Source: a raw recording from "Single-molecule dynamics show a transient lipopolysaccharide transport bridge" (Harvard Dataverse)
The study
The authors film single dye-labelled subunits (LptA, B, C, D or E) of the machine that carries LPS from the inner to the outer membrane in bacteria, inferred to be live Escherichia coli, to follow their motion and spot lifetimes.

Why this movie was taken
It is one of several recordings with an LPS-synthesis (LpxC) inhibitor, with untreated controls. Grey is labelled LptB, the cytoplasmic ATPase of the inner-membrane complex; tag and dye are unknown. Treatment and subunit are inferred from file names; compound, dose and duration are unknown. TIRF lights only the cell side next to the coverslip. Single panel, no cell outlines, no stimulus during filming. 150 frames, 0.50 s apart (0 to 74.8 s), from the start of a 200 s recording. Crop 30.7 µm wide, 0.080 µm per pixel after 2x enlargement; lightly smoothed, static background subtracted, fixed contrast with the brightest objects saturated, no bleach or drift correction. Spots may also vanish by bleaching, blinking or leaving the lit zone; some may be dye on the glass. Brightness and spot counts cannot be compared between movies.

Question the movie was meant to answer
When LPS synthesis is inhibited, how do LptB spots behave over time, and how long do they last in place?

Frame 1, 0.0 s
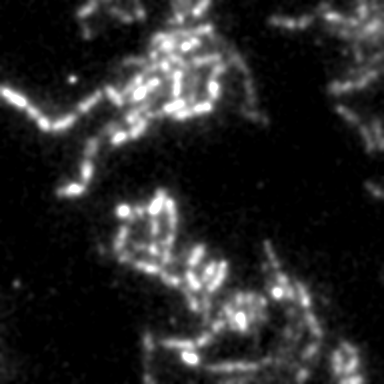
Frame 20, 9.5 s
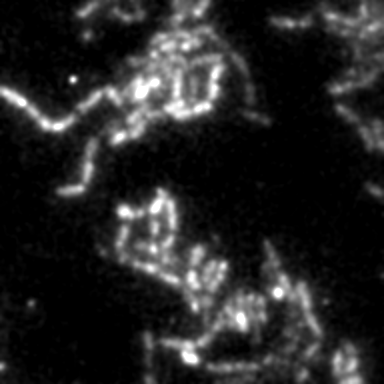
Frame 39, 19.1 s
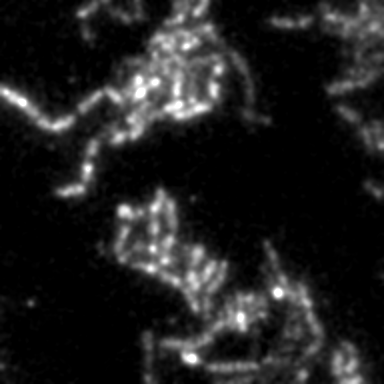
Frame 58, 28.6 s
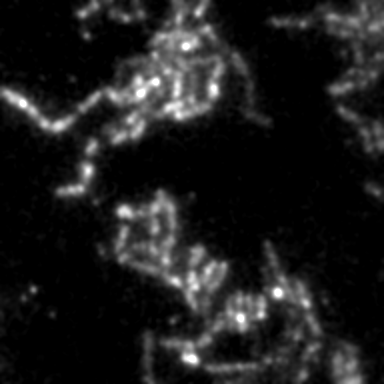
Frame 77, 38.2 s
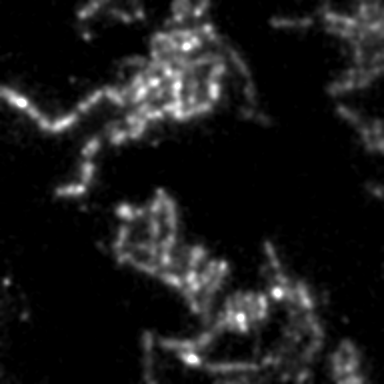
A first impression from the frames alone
LptB pattern is unusually static in the presumed LpxC-inhibited cells. The frames show that the arrangement inside cells at 74.8 s is still recognisable from 0 s, although signal falls to about half. The summary gives a pattern self-correlation of 0.83 at 10 s and 0.77 after 70 s here, 0.75-0.84 and 0.66-0.73 in three other treated movies, and about 0.5 and 0.28 in two controls. From other work, cargo loss and machine disassembly would predict more free, mobile LptB, so a more static pattern runs against the simple expectation. Inference: LptB may be held in stalled or clustered complexes, or the inner membrane may be less fluid. Higher label density averaging motion away is an equally live explanation.

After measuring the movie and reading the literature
Frozen-looking LptB pattern needs no stopped molecules
In four of four presumed inhibitor-treated movies the fluorescence pattern persists for over a minute while in two of two untreated movies it reshuffles, but steady extra light or denser labelling added by computer to the untreated movies gives the same persistence, so the movies do not show that the transport ATPase has stopped moving.

LptB is the ATPase that powers LPS export. Tests needed to claim it has stopped moving are missing: no density-matched recording, treated dye-only sample, unrelated membrane protein or fast tracking. My decay-shape test cannot see a two-fold slowing, so mobility stays undetermined.

What is seen is solid. In 4 of 4 treated movies, pattern correlation after 70 s is 0.68-0.78; in 2 of 2 controls it is 0.28-0.29. Repeats, saturation and drift do not explain it. All six movies appear to come from one day.

The frames suggest why. Control cells are peppered with discrete spots that come and go; treated cells are mostly filled shapes with weak spots on top. Measured per unit of light, the fixed structure is almost the same in both, 0.0056-0.0070 against 0.0057 at fine scale, while the changing structure is about 5-9 times weaker in treated cells. So the treated movies do not contain clearly more fixed pattern; they contain less visible change.

I then altered controls without changing any molecule's motion. Summing seven time windows, a stand-in for denser labelling, raised 5 s correlation from about 0.56 to 0.87-0.89, at or above all four treated movies. Adding steady cell glow until fluctuation matched gave 10 s correlations within 0.04 of the real ones in 8 of 8 pairings. The statistic therefore does not require immobile LptB.

Some results go the other way. Blurred glow halves the fixed structure, so the extra light must follow the cell pattern. Slow change beyond a minute is larger in 3 of 4 treated movies, most in main, which also bleached most. Only 8 of 251 treated patches share the main control range of fluctuation, too few for a common curve. Main's one-step off-cell spots are not dimmer than in controls, though its cells are only slightly brighter, which argues against a fifteen-fold copy increase there.

The cause is inferred: more labelled copies, or patterned background or dye in damaged cells. LpxC inhibitors are reported to widen and permeabilise E. coli (PMC10998244). The nearest opened study reports LptA and LptD loss and infers disassembly (PMC8727689), without measuring LptB motion. Stalled LptB remains possible at about one in ten.

The deposit underlies Figure 3c, but the paper could not be opened, so what it plots is unknown. Crops were spot-rich with per-movie contrast, and averaging of unresolved copies is itself a candidate cause. This is a real image difference with an ordinary optical or labelling explanation, limited to these six movies.

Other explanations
These are sources of the extra steady light and partly overlap.
A. More labelled LptB copies of ordinary mobility (about 40 %). FOR: summed windows; unchanged relative static structure, as averaging of copies predicts; covariance/mean stays nearly constant during bleaching (main 0.48->0.43). AGAINST: fluctuation index rises only 1.34-fold in main when signal falls to 0.64 (1.57 expected; a check, my arithmetic). One-step off-cell spots in main (about 35-100 grey) look no dimmer than in controls (about 30-170), while cell mean is only 70 vs 56, so about 15-fold more equal emitters is hard to reach there; the dataset warns against such cross-movie comparison, and spots in the other treated movies are mostly dimmer.
B. Background or taken-up dye, wider or out-of-focus cells (about 35 %). FOR: glow matching, small steps, reported permeabilisation by LpxC inhibitors (PMC10998244). AGAINST: halved static structure in the blurred model; it must also bleach at about the pace of the fluctuating part.
C. LptB in stalled or clustered immobile complexes, or a stiffer inner membrane (about 12 %). FOR: cell-patterned steady light; larger slow term, clearest in main. AGAINST: static fine structure is not above control in 2 of 4 treated movies (0.0056, 0.0057) and only slightly in the other two (0.0065, 0.0070 vs 0.0057); extra slow change is also expected from bleaching.
D. More freed, fast, blurred LptB (about 10 %): fits reported machine disassembly (PMC8727689); untestable at 0.5 s frames with unknown exposure.
E. Drift, repeated frames, saturation: rejected as main cause.

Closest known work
Nearest opened: PMC8727689. Same: LPS synthesis blocked at LpxC in E. coli, Lpt machine examined; LptA and LptD are lost and disassembly is inferred. Differs: western blots, no LptB motion. Left as new here: only an image-statistic difference with an ordinary explanation.
PMC10998244 (opened): five LpxC inhibitors for 5 h make cells shorter, wider and permeable to propidium iodide; about 50 % or fewer intact. No Lpt imaging; dose and time here unknown.
PMC11898776 (opened): cites the source as Single-molecule dynamics show a transient lipopolysaccharide transport bridge (2023), for bridge detection; no inhibitor/LptB mobility test in the passages read.
PMC12498426 (opened): in vitro NMR; bridge contacts modulated by LPS and nucleotide.
PMC5147803 (search abstract only): TonB/FepA tracking, no LpxC inhibition mentioned.
PMC10842706 (source): tried, not available.

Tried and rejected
Whole-frame correlation (0.91-0.95 treated, 0.71 control at 70 s) is dominated by black background; replaced. Global bleach normalisation left main with a slow term of 4.25 at 60 s; local correction reduced it to 2.48, so part is uneven bleaching. Decay ratio as proof of equal mobility: dropped, near scale-free. Featureless glow as the whole explanation: narrowed after it halved static structure. Off-cell spot brightness at fixed threshold was threshold-dominated; step traces used, though hand-picked. First photon-transfer script failed; the repeat bounds gain only loosely.
Processing: the given smoothing, 2x enlargement and background subtraction cannot by themselves make the pattern differ between conditions, since both got the same type of processing. But crops were chosen as spot-rich, contrast is per movie, only the first 75 s of 200 s is used, and motion is averaged over an unknown exposure; unresolved copies averaging within a spot-width is precisely a candidate cause.

